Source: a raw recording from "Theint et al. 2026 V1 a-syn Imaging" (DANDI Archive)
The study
The authors inject primary visual cortex (V1) of Thy1-jRGECO1a mice with alpha-synuclein pre-formed fibrils, which seed aggregates like those of Lewy body dementias, or with a control solution, then image the awake mice through a cranial window over the following months.

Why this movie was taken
It is one of many recordings made to compare spontaneous and visually evoked activity between groups and times; it was not chosen for what it shows. Mouse 904, awake and head-fixed before a black screen, no visual stimulus, 3 months after injection; the file does not say which injection it had. Two-photon imaging of upper-layer V1. The red calcium indicator jRGECO1a brightens when neurons and their processes fire; it does not report aggregates. Left: fluorescence. Right: same field, rise above each pixel's 30th percentile in this clip (0 to +80%, black to white); faint flickering grain is photon noise. A 59.6 s excerpt of a longer recording: 150 frames, 0.4 s apart, each averaging 4 raw frames (10 Hz), so fast events are blurred. Pixels 1.1 µm, each panel about 410 µm wide. Sideways motion was aligned (largest shift 9 raw pixels); motion in depth remains, and bleaching is uncorrected. The view may be rotated or mirrored.

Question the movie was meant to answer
Without a visual stimulus, which neurons in this field change in brightness, how often, and singly or together?

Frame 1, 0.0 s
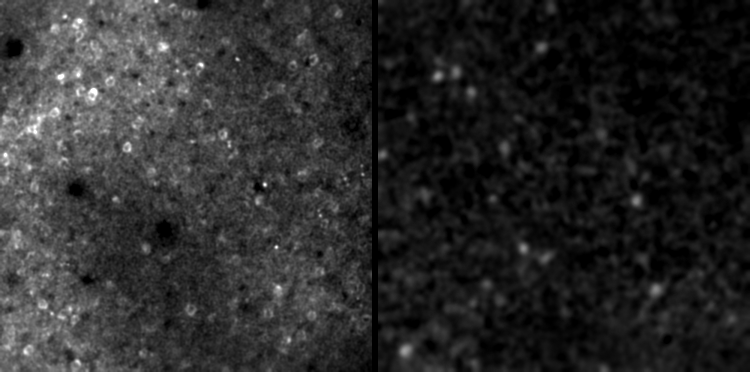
This is a layer of awake mouse visual cortex, where neurons expressing jRGECO1a (mainly glutamatergic pyramidal cells in Thy1-jRGECO1a lines, PMC6181368) sit in a dense mesh of dendrites and axons, the neuropil. Many somata appear as rings because the indicator fills the cytoplasm and largely spares the nucleus. The large dark round gaps are probably blood vessels cut across, and the smaller ones capillaries or unlabelled cells. The brightest tiny specks may be autofluorescent or accumulated indicator, so steady brightness alone does not mean firing.

When a neuron spikes, calcium enters through voltage-gated channels, binds the indicator and brightens the cell, then is pumped out. In V1 of anaesthetised Thy1-jRGECO1a mice the signal halves in roughly 0.1 to 0.2 s after a response peak (PMC6181368), so a cell that stays bright for a second has probably kept spiking. With no visual stimulus, activity reflects recurrent cortical input, long-range input and behavioural state. The recording asks whether cells fire singly or together; the injection is unknown, so no effect of alpha-synuclein can be inferred.

At this moment activity is sparse: roughly a dozen soma-sized spots stand modestly above their surroundings, including a group of three neighbours and scattered single cells, over neuropil that is itself slightly raised, about 6% above baseline. One frame cannot show whether these cells are rising or decaying.

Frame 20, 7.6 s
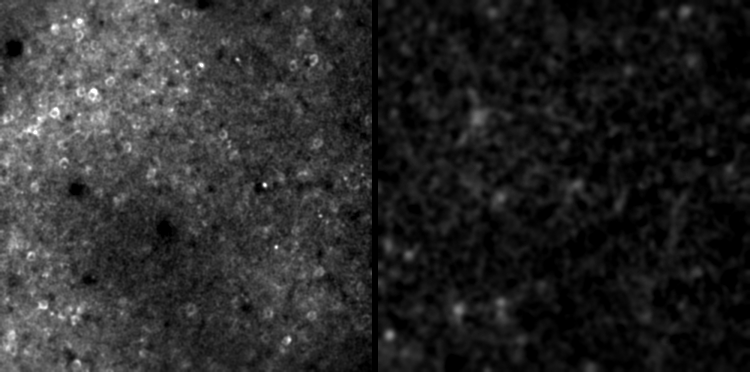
Individual neurons fire in brief, separate bouts on top of a signal that rises and falls across the whole field. The clearest is a ring-shaped soma that sits near baseline at the start, exceeds the +80% scale at 1.2 s, is still bright at 1.6 s and is back near baseline by 2.4 s, which fits a spike burst that tails off over about a second. At 1.6 s two more somata are strongly raised and about ten cells are active as the neuropil reaches 10% above baseline, the most crowded moment of this stretch. The three neighbours seen at the start have faded by 1.2 s, and largely different cells brighten at 2.4 and 4.0 s, so the active set turns over within a second or two.

The neuropil then swings widely: near baseline at 4.8 to 5.2 s, raised at 5.6 to 6.0 s, and about 8% below baseline at 6.8 to 7.2 s, when almost no soma is active. By 7.6 s it is raised again with a few somata. The lull probably reflects a dip in shared synaptic input or arousal. A loss of focus is unlikely, because the small fixed specks, which should dim if the tissue moved in depth, keep their brightness throughout it.

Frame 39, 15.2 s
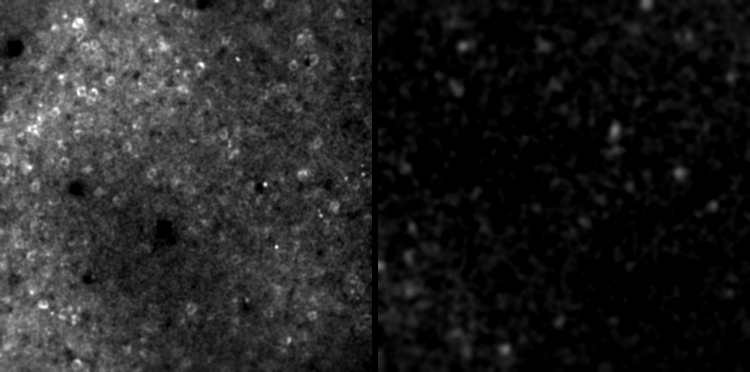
Single neurons fire strongly while the field-wide signal comes and goes around them. The neuropil is raised at 8.8 s, near baseline at 10.0 s, raised again from 10.4 to 11.2 s, at baseline at 12.0 s, up at 12.4 s and slightly below baseline at 12.8 s. Swings that last well under a second fit brief volleys of shared synaptic input or changes in arousal.

At the 11.2 s rise, one soma brightens together with a thin beaded line leading away from it for nearly 100 µm. This could be its own dendrite or axon filled with calcium by spikes, but one bead was already raised at 8.8 s while the soma was quiet, so at least part of the line is probably another cell. Soma and line have faded by 12.0 s.

At 12.4 s, with the neuropil up, a ring-shaped neuron exceeds the +80% scale alongside several other cells. At 12.8 s the neuropil and most of those partners have dropped, yet this neuron is just as bright, and it fades only through 13.2 to 14.0 s. It joined a shared event but kept firing on its own, so its own inputs set how long it fired.

By 15.2 s only scattered cells are modestly raised, and neither strong responder has visibly fired again.

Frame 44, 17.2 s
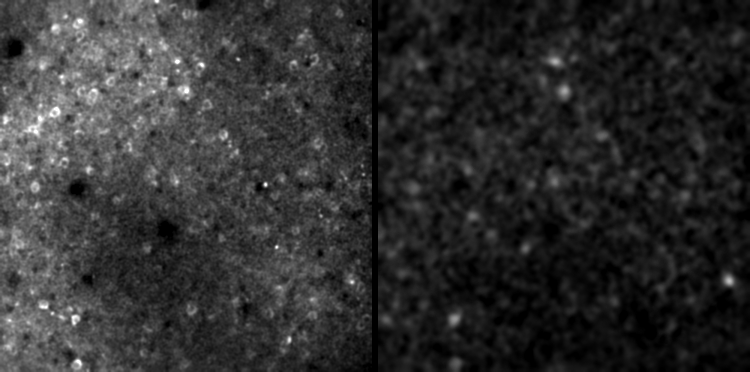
Neurons again brighten briefly and mostly at different times, and one of them is active twice. A soma beside the large central vessel rises sharply at 15.6 s, stays raised at 16.0 s, is nearly at baseline at 16.4 s, brightens again at 16.8 s and is weak by 17.2 s. Two short spike bursts about a second apart are the likely cause; the nearby fixed specks and neighbouring cells keep their brightness, so the cell probably did not slip out of the focal plane and back.

At 16.4 s, with the neuropil low, a small group on the vessel's other side and a distant soma brighten, then fade within 0.4 s. By 17.2 s the neuropil has risen across the field, and a few scattered somata stand out above it.

Rings that appear and vanish here are those of cells whose calcium is changing, while the pattern of inactive cells stays as constant as elsewhere in the recording. The turnover and the neuropil flicker are therefore more likely activity than tissue moving through focus.

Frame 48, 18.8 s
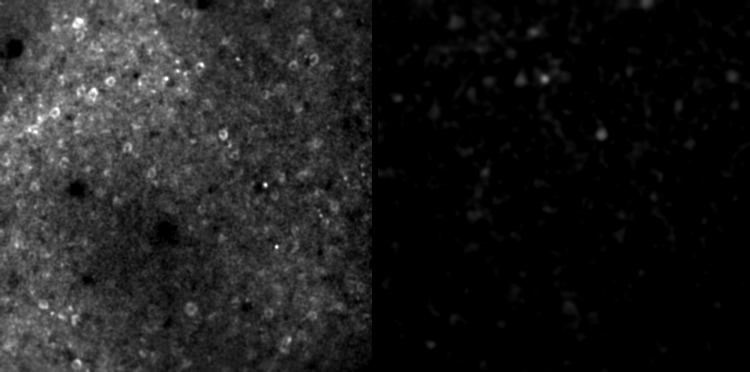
Two neurons about 70 µm apart fire one after the other rather than together. The first brightens at 17.6 s, peaks at 18.0 s and is back near baseline at 18.4 s, just as the second exceeds the +80% scale; by 18.8 s the second is only weakly raised. Both are ring-shaped somata, so brief spike bursts are the likely cause, but one such sequence does not show that the first drove the second.

At 18.4 s several scattered cells brighten alongside the second neuron, including two close neighbours already faintly raised at 18.0 s. This is the most synchronous moment of the interval, yet the cells differ greatly in strength.

The neuropil alternates, raised about 10% at 17.6 s, lower at 18.0 s, partly raised at 18.4 s and slightly below baseline almost everywhere by 18.8 s. Fixed specks and the outlines of inactive cells do not change with it, so these drops probably reflect shared input switching off within a few tenths of a second, which the fast indicator can follow.

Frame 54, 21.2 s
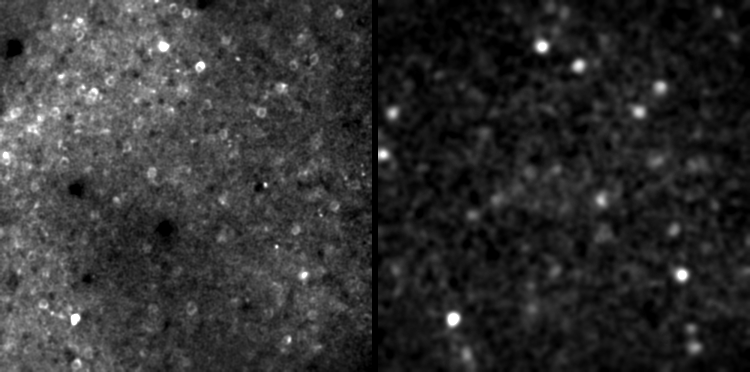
Neurons across the field now fire in the most synchronous episode so far, after more than a second of near quiet. From 18.8 to 20.0 s only a few cells rise, mostly weakly, over low neuropil. The neuropil lifts at 20.4 s as the soma beside the central vessel, the one that fired twice around 16 s, brightens again. At 20.8 s several distant somata join, two of them about 45 µm apart, one beyond the +80% scale. By 21.2 s those two and a central cell are still bright, another has largely faded, and new cells peak, including a strong one far across the field.

About a dozen somata are active at 20.8 s and again at 21.2 s, with partly changed membership, so the recruitment is staggered rather than simultaneous. Cells firing independently at these rates would seldom coincide in such numbers. Shared excitatory input or a brief arousal change probably brings many cells near threshold, with each cell's own inputs setting whether and when it fires. Movement would hardly brighten so few somata so strongly, and the fixed specks stay steady.

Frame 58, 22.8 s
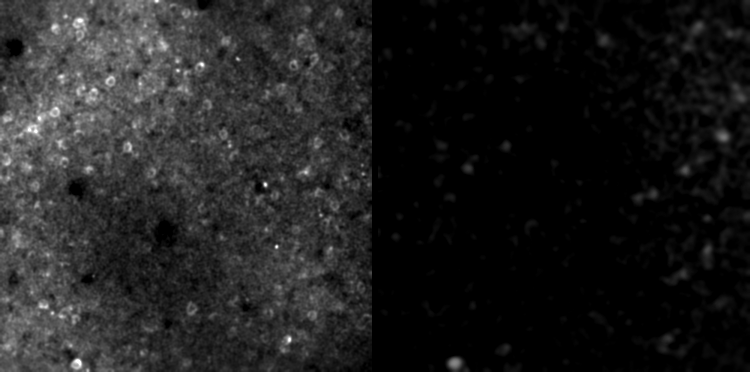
The episode turns over rather than simply stopping. At 21.6 s about a dozen somata are still active, but only a few of them were bright at 21.2 s, and at 22.0 s several widely separated cells stand out, none of which was clearly active at 21.2 s. The neuropil meanwhile climbs to 11% above baseline at 22.0 s, its highest so far. Shared drive therefore seems to continue for more than a second while the cells that cross threshold keep changing, so it is not repeatedly recruiting one fixed ensemble.

One soma behaves differently: about 50 µm from a neuron that was bright at 21.2 s, it climbs through 21.6 s, exceeds the +80% scale at 22.0 s, is still clearly raised at 22.8 s and near baseline at 23.2 s in the following moments' start. Continued spiking over about a second would explain this slower course better than clearance alone.

The neuropil declines at 22.4 s and at 22.8 s falls to baseline or below over most of the field, but stays slightly raised along one side. The fixed specks hold their brightness, so the lopsided drop may be shared input ending later on that side rather than the tissue tilting through focus.

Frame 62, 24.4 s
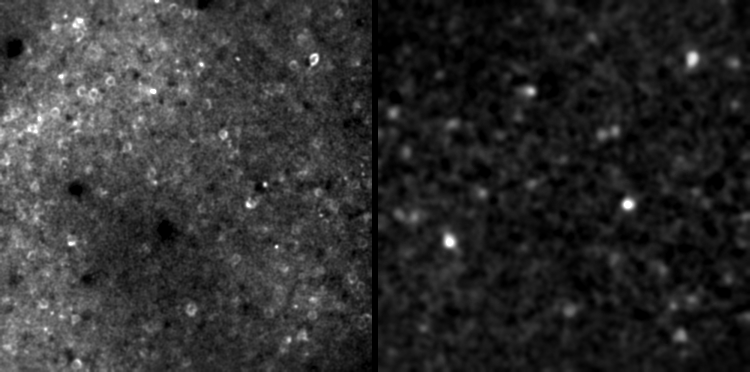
Neurons across the field fire together again after about a second of near silence, repeating the quiet-then-burst sequence that preceded 21.2 s. By 23.2 s the slowly decaying soma from the last note has almost returned to baseline, and the neuropil is low everywhere, including the side that had stayed raised. One soma fires largely alone at 23.6 s and is much weaker by 24.0 s.

The neuropil then begins to lift, and at 24.4 s it is raised across the field while four somata, each roughly 160 µm or more from the others, brighten strongly and several more do so weakly. All four were at or near baseline at 24.0 s, so this recruitment is tighter than the staggered one before. Such wide spacing suggests shared excitatory input or a brief arousal change rather than local spread, though neither is measured here.

One of the four is the ring-shaped neuron that fired strongly at 12.4 to 13.2 s, so it returns with new partners. Almost none of the cells active at 20.8 to 21.2 s take part, so the two bursts recruit different sets.

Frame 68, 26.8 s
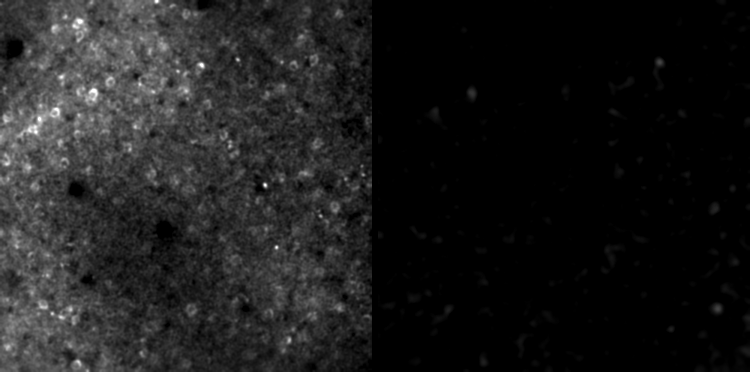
The burst at 24.4 s breaks up into another succession of mostly different neurons, ending in the deepest lull of this stretch. By 24.8 s three of the four strong responders have dimmed sharply and one stays bright. A soma that was only weakly raised at 24.4 s now exceeds the +80% scale, so it peaks about 0.4 s late, and a neighbour about 45 µm away joins it.

After a sparse moment at 25.2 s, the neuropil rises again through 26.0 s, when two somata about 30 µm apart brighten together near the edge of the field. One is almost gone by 26.4 s, while the other is still bright and fades by 26.8 s. Such close neighbours should share most depth movement, so their different decays probably reflect different spike trains: shared onset, separate duration.

At 26.8 s nearly the whole field lies at or below baseline, with only a few somata faintly raised. Fine structure is as sharp as before and the fixed specks are undimmed, so shared input has probably dropped.

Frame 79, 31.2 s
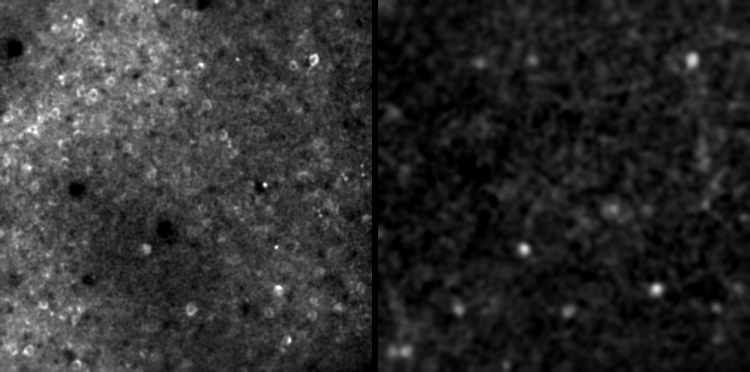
Neurons leave the lull for another staggered succession, and one cell now fires again and again. By 27.6 s the neuropil has lifted and several somata are bright, including two about 30 µm apart beside a vessel, joined by a raised band that may be a process or overlapping neuropil. By 28.4 s one of the pair has faded and the other lingers weakly, while mostly different, widely spaced cells brighten.

One of these is the ring-shaped soma that fired at 12.4 s and in the 24.4 s burst. It is bright at 28.4 s, weak at 28.8 s, near baseline at 29.6 s and bright again from 30.4 to 31.2 s. Its ring stays visible when dim, so separate spike bouts explain this better than focal drift. A soma at the field's edge also fades at 28.8 s and recovers modestly at 29.6 s.

The neuropil is low at 29.6 s but raised by 31.2 s, as two more distant neurons join. One is the soma seen with a beaded line at 11.2 s. The line does not brighten this time, so it was probably not simply that cell's own process. Cells probably share fluctuating drive, yet repeat on their own schedules.

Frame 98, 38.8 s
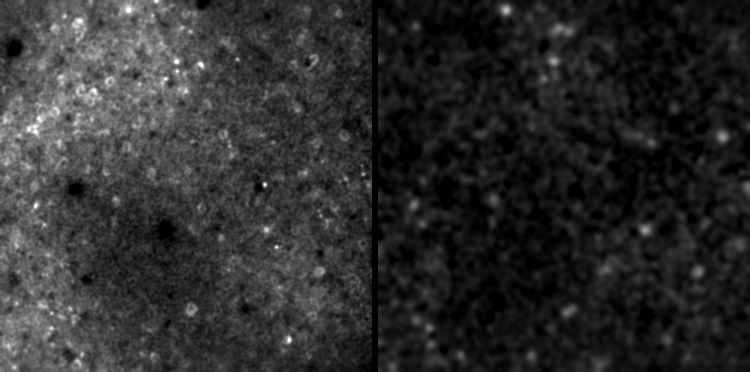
Several neurons fire repeatedly, against a background of partners that mostly changes. The soma beside the central vessel exceeds the +80% scale at 31.6 s and has faded by 32.4 s. The ring-shaped soma singled out at 31.2 s is silent at 32.4 s, fires at 32.8 to 33.6 s and 36.0 to 36.4 s, and is moderately bright once more at 38.0 s, its ring remaining visible when dim.

Activity builds to another crowded moment. At 33.6 s roughly ten somata are raised, including three within about 75 µm on one side of the central vessel, and at 34.0 s the neuropil reaches 9% above baseline as two neighbours about 40 µm apart exceed the scale. A soma at the field's edge then stays strongly raised from 35.2 to 36.0 s, long enough to imply continued spiking, and two others join it at 36.0 s. Four cells active together at 28.4 s, the ring-shaped and edge somata among them, fire again at 36.0 to 36.4 s, but one such recurrence could be chance.

A participant of the 33.6 s group is bright again at 37.2 to 37.6 s, when few other cells are, so the same neuron can fire in company or nearly alone. By 38.8 s scattered cells rise weakly as fine detail starts to soften, so those responses are uncertain.

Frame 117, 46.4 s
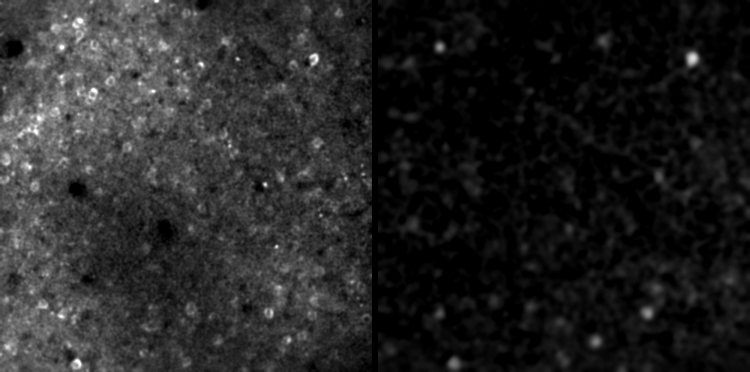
The tissue moves, probably because the animal does, and a burst of firing follows. At 39.2 s sideways motion smears the cells, so firing is hard to judge there. By 40.4 s the field is sharp again and about ten somata are active, seven strongly and some beyond the +80% scale, including one about 60 µm from the central vessel that has been raised since 39.2 s. In darkness about a quarter of mouse V1 excitatory neurons respond to running (28%, PMC5030095), so movement-related input is plausible, though running is not recorded here.

Somatic firing and the neuropil then part company. The neuropil drops below baseline at 40.8 s and to about 9% below at 42.0 s, its lowest so far, while several somata stay raised at 41.2 s. At 42.4 s the two somata about 45 µm apart that fired together at 20.8 to 21.2 s brighten together again. At 42.8 s the neuropil jumps to about 10% above baseline across the field, with no soma strongly raised, then sinks to 8% below at 44.4 s. Fixed specks do not follow these swings, so shared input or axons from elsewhere are likelier sources than focus.

One soma is bright at 42.4 to 42.8 s, quiet at 44.0 s and bright again at 44.8 to 45.2 s. By 46.0 to 46.4 s the repeatedly active ring-shaped neuron fires strongly once more.

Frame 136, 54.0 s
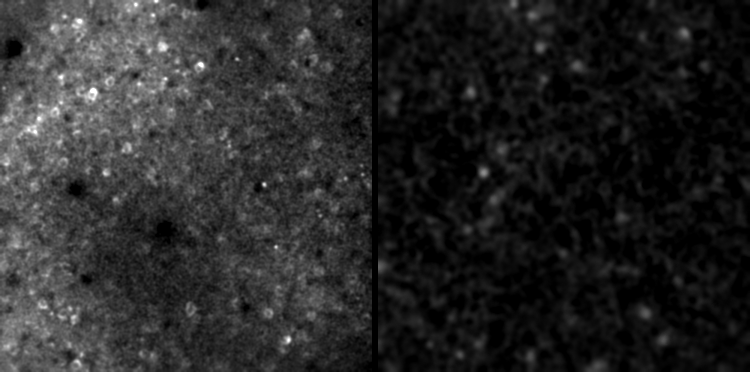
Neurons fire sparsely, in groups that change from moment to moment, until one gives the strongest transient so far. The repeatedly active ring-shaped neuron is quiet from 46.8 s, fires again at 48.8 to 49.2 s and is quiet by 50.4 s. Close neighbours can act separately: one soma brightens at 47.6 s, and another about 25 µm away exceeds the +80% scale at 48.8 s as the first goes dark.

At 51.2 s the soma beside the central vessel rises far beyond the scale, then fades through 51.6 and 52.0 s; it fires again, less strongly, at 53.6 s. A prolonged spike burst is the likely cause. Only a few other cells are strong at that moment, so this neuron, which joined several group events earlier, can also fire hard largely on its own.

The neuropil is raised by about 4 to 8% from 48.4 to 51.2 s, its longest plateau, though few somata are strong. It dips below baseline at 52.4 s and peaks at about 10% at 53.6 s. Neuropil can include axons of neurons outside this plane, so its signal need not match local somatic firing. At 54.0 s several cells rise weakly, but fine detail is softening, so these responses are less certain.

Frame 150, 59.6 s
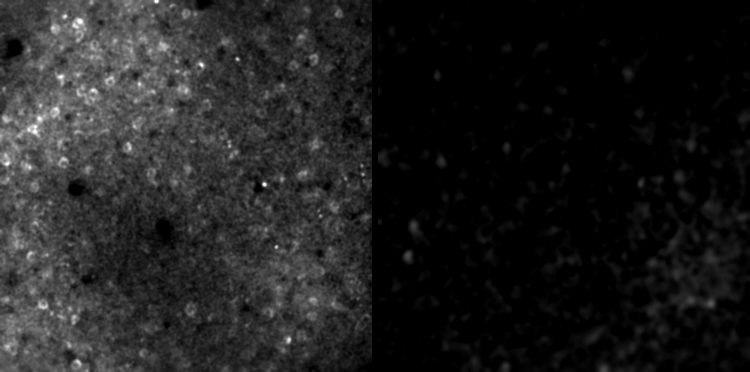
A second movement is followed by firing in many of the cells that fired after the first. At 54.8 s the tissue moves sideways fast enough to smear the cells, probably as the animal moves, so firing cannot be judged there. From 55.2 to 56.0 s about a dozen somata are active, and about half of them, including the one some 60 µm from the central vessel, were also active at 40.0 to 40.8 s, the closest match between any two separate moments of the recording. Three of these had also brightened at 18.4 s without visible movement, so a loosely recurring group is plausible. Movement shifting the same cells in depth is less likely, because the fixed specks have regained their brightness by 55.6 s.

Two somata about 35 µm apart are strong at 56.0 s, another fires at 56.4 s, and the field dims at 56.8 to 57.2 s. At 57.6 s the neuropil is raised broadly and three somata, each about 160 to 180 µm from the others, fire strongly, one beyond the +80% scale and still bright at 58.0 s, with several weaker ones. By 59.6 s the clip ends in a lull, with only one corner's neuropil slightly raised.

Over the minute, neurons fire briefly, some repeatedly, alone or in loose groups. Shared drive probably biases when they fire without strictly fixing which ones do.

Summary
Neurons in this layer of awake V1 fire in brief bouts, reported by jRGECO1a as calcium enters during spiking and is then cleared. The active set turns over within about a second. One soma peaked at 1.2 s and was near baseline by 2.4 s. Widely spaced neurons sometimes joined in looser episodes: about a dozen somata at a time at 20.8–21.6 s with changing membership, four strong ones at 24.4 s, about ten at 33.6 s and at 40.4 s, and three strong ones at 57.6 s. The strongest single transient came from a soma beside the central vessel at 51.2 s.

The neuropil, which mixes local processes with axons from elsewhere, swung between about 9% below and 11% above baseline, mostly within a second. It tended to rise when more somata were active, but somata also fired when it was low (12.8, 41.2 s), and at 42.8 s it jumped with no soma strongly raised. Fixed bright specks did not follow these swings, so they are probably neural: shared input or arousal biases firing times, while each cell's own inputs determine whether it joins. In anaesthetised mouse cortex the neuropil signal tracks the local field potential (PMC9950142). Sideways movement smeared 39.2 and 54.8 s, and the clip ends in a lull.

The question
Largely answered at 0.4 s resolution. Roughly 180 soma-sized sites rose at least once by more than 25% over their surroundings, many only once or twice, with usually a few and at most about a dozen active in one frame. Most transients last 0.4–0.8 s. A few cells repeat often: one ring-shaped soma fired about a dozen times, including 12.4, 24.4, 28.4, 30.4–31.6, 32.8–33.6, 36.0, 46.0 and 48.8 s, and the soma beside the central vessel about as often. Cells fire nearly alone (23.6 s) and in groups. They coincide more than independently timed cells would, yet successive bursts mostly recruit different cells; the clearest partial recurrence is between 40.0–40.8 and 55.2–56.0 s.

Spike order and exact counts remain unresolved: averaging to 0.4 s hides order, weak responses merge with noise, and small depth shifts cannot be excluded. The injection is unknown, so this says nothing about alpha-synuclein.

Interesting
1. After each of the two movements (39.2, 54.8 s) an overlapping group fired: about half the cells active at 55.2–56.0 s were active at 40.0–40.8 s, and three had also fired at 18.4 s without visible movement. They may share movement-related input. Confidence is moderate for the overlap, low for the cause, since there were only two movements. Recording running and pupil over many bouts, with a calcium-independent fluorophore as a focus control, would test it.

2. Lulls precede several episodes (20.8–21.2, 24.4, 57.6 s), but not all: those at 34.0 and 40.4 s had no deep lull before them. This could reflect cortical state. Confidence is low to moderate. Local field potential recordings would test it.

3. Close neighbours can separate or pair. Two somata about 30 µm apart brightened together at 26.0 s, but one had nearly gone by 26.4 s while the other stayed bright; another pair about 45 µm apart fired together at both 20.8–21.2 and 42.4 s. They may share input but differ in spike number. Confidence is moderate. Fast imaging with targeted electrical recording would distinguish these.

